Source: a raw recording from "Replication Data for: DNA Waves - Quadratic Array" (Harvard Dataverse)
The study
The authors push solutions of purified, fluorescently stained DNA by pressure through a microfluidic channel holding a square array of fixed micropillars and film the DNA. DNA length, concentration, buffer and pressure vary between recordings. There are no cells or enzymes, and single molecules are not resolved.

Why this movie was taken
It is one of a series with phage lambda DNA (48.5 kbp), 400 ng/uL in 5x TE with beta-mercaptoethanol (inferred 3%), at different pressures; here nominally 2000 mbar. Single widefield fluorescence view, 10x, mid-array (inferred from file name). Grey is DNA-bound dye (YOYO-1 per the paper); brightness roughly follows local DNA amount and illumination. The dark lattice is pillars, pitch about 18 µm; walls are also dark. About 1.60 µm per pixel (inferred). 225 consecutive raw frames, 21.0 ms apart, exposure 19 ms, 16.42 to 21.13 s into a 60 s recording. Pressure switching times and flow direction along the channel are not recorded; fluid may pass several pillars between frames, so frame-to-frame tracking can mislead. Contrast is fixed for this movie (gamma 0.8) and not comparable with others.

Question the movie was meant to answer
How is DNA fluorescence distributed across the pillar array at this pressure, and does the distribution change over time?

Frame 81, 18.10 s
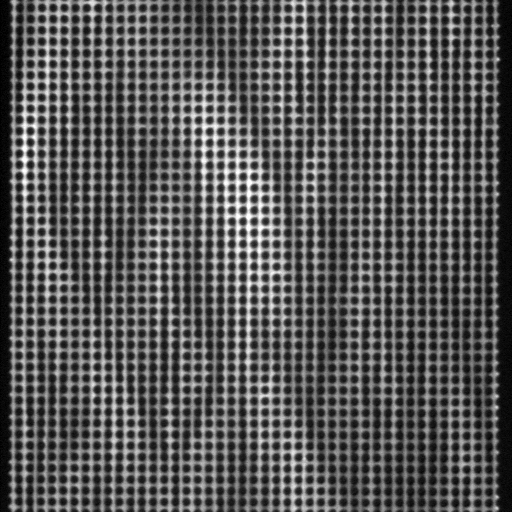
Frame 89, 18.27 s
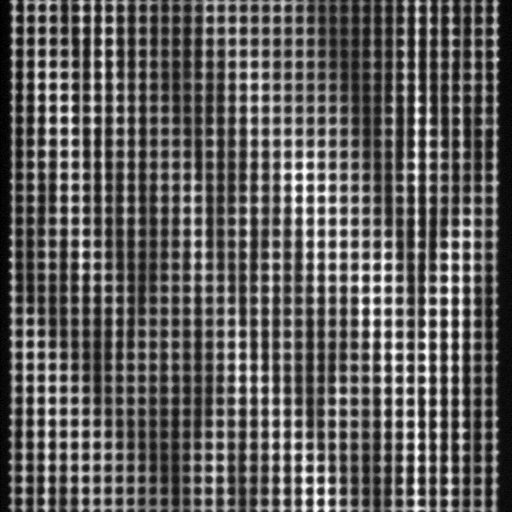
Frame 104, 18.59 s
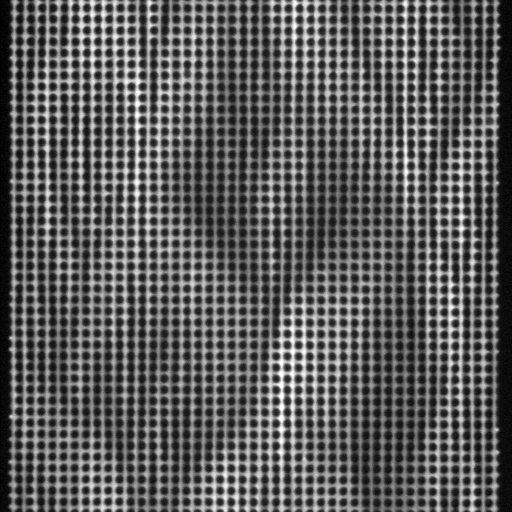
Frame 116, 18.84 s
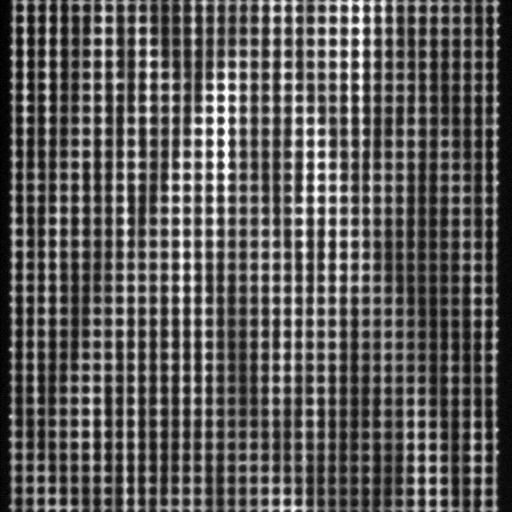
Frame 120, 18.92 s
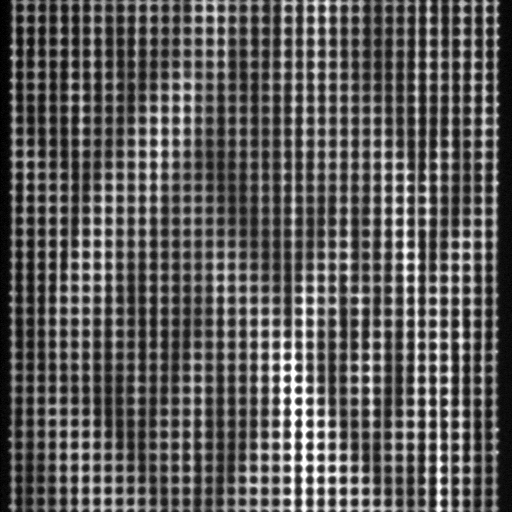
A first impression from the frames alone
Bands may be travelling waves of pillar-wake filling rather than mainly waves of DNA concentration. Seen: rich zones have filled gaps. Poor zones often keep DNA in the lanes while their gaps go dark, and the summary found gap signal varying about twice as much as lane signal. At 19.76 s a moderately bright patch has gaps filled as fully as a rich zone. Known: stagnant pockets between pillars in square arrays can be DNA-poor. Inference: the travelling object could be cross-lane flow that flushes DNA into normally depleted wakes, with brightening partly a consequence. This would also allow fast signal changes without long-distance DNA transport. The lanes vary too, so it cannot be the whole account.

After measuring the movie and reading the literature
Pillar gaps often fill before lanes brighten
As bright DNA bands pass through a pillar array, the DNA-poor gaps between pillars fill and the DNA there tilts at the same moment, on average slightly before the open lanes reach their peak, but the lanes also brighten strongly and many single bands do not follow this order.

When concentrated lambda DNA is driven fast through a square pillar array, bright oblique bands run along the channel. Are these waves of DNA concentration, or waves of filling of the sheltered gaps between successive pillars? Both take part, and the mechanism the reader proposed is not shown.

First, what failed. The reader predicted that tilt of the DNA bridges should lead gap filling. Once the lane contribution is taken out, tilt and filling coincide at 2000 mbar: lag 0.02 frame, tilt first in 33 of 70 bands and second in 29, and a regression residual puts filling 0.17 frame earlier. At 750 mbar the pooled lag favours tilt by 0.6 frame, but only 8 of 24 bands agree. Fluid velocity could not be measured.

What is seen: gap signal varies about twice as much as lane signal per site, CV 0.34 against 0.18, 1.6-fold in coarse averages. The darkest tenth of gaps lose half their signal while their lanes keep 85%. Moderately bright patches near frame 160 do have gaps filled like rich zones, though such patches are uncommon (12% of the best filled are below median brightness).

Wake filling alone cannot be the band: lanes rise from 101 to 162 grey, also at fixed filling, whereas redistribution would dim them. Nor is gap signal a fixed function of lane signal: lane explains 67% of gap variance, and adding tilt gives 82%, or 80% held out. Across low-pressure static stripes gap follows lane nearly proportionally.

On average the pocket front precedes the lane peak: tilt by 1.0 and gap/lane ratio by 0.9 frame, in 9 of 9 time blocks. By band this is a tendency: tilt before lane in 50 of 70, ratio in 40 of 70; at 750 mbar 15 and 19 of 24. Whole gap signal leads in 35 of 70 with 18 against.

Could processing have made this? A synthetic movie with a fixed gap-lane relation, passed through the same lattice, gamma and averaging, gives no lag and little tilt. Frames are consecutive raw frames, so excerpting does not mix times; the view is a depth projection, and 19 ms exposure blurs motion, so lags near one frame rest on averages. Correcting tilt for lane gradients keeps its lead but changes its size. Only two movies have bands.

The source paper could not be opened. PMC10893274, nearest, already describes DNA-poor gaps, orientation switching, and accumulation and shedding in this array; PMC10603618 reports vortices vanishing just before waves at triangular pillars. What remains is the lane-gap split and the average lead. Because bands may move slower than fluid (inference), order at a pillar is not cause.

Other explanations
1. Concentration wave with gap signal a fixed function of lane signal: rejected as a full account by the synthetic control (R2 0.999 and no lag) against R2 0.675 and lags in the real movie. About 5%. 
2. Pure wake filling at constant lane DNA: rejected, since lanes brighten, also at fixed filling. About 3%. 
3. Optics, gamma, registration or geometry: the synthetic movie passes through the same lattice, gamma and sampling and gives no lag or lean; lane gradients predict lean s.d. 0.0002 against 0.0147. Against me: lean correlates with the mixed derivative of the lane field (r -0.54), and removing it changes |lean| to gap from 0.40 to 1.24 frames and to lane from 1.04 to 1.83, and lowers R2 from 0.816 to 0.732. So lag sizes are uncertain. About 5%. 
4. Tilt and filling are one event (vortex collapse or blob shedding): favoured for 2000 mbar by the zero |lean| to ratio lag. It is compatible with, and narrows, the main explanation. About 65%. 
5. Tilt drives filling (the reader's mechanism): prediction not met at 2000 mbar, mixed at 750. About 15%. 
6. Brightness changes from dye or DNA orientation rather than amount: untested.

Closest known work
PMC10893274 (opened) is nearest: same group, DNA and quadratic array. Wave peaks have higher concentration and extension with synchronised orientation; between left/right switching events dark low-DNA regions form in the gaps, with accumulation and shedding of DNA in gap vortices; stagnation zones are said to precede other effects; 'dead zone washing' is cited. Left as new: the split into lane and gap signal, the measured departure from a fixed function, and the average lead over the lane peak. 
PMC10603618 (opened), triangular pillars: vortices vanish immediately before a wave passes, waves bring abrupt DNA accumulation in the vortices, wakes vanish as the wave passes, intensity around one pillar is plotted. Differs in pillar shape; no lane-gap lag in the passages read. 
PMC9611613 (passages only): waves in DLD arrays; nothing on lane versus gap seen. 
PMC6368571 (abstract only): elastic waves between two obstacles, not concentration.

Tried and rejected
'Lean leads gap filling' was in my first draft, from |lean| to gap 0.40 frame; it fails when the lane part of the gap signal is removed (0.02 to ratio, -0.17 to residual; 33 of 70 bands before). Residual filling against lane has only a weak lagged correlation (r 0.16 and 0.13). Fixed-function models: insufficient. Lean as a product of lane gradients: too small and wrong sign. Sideways band motion by lean sign: 0 columns at one frame, none detected. Flow speed from fine lane texture: follows the bands, so not separable. Texture direction at 25 mbar: inconclusive.

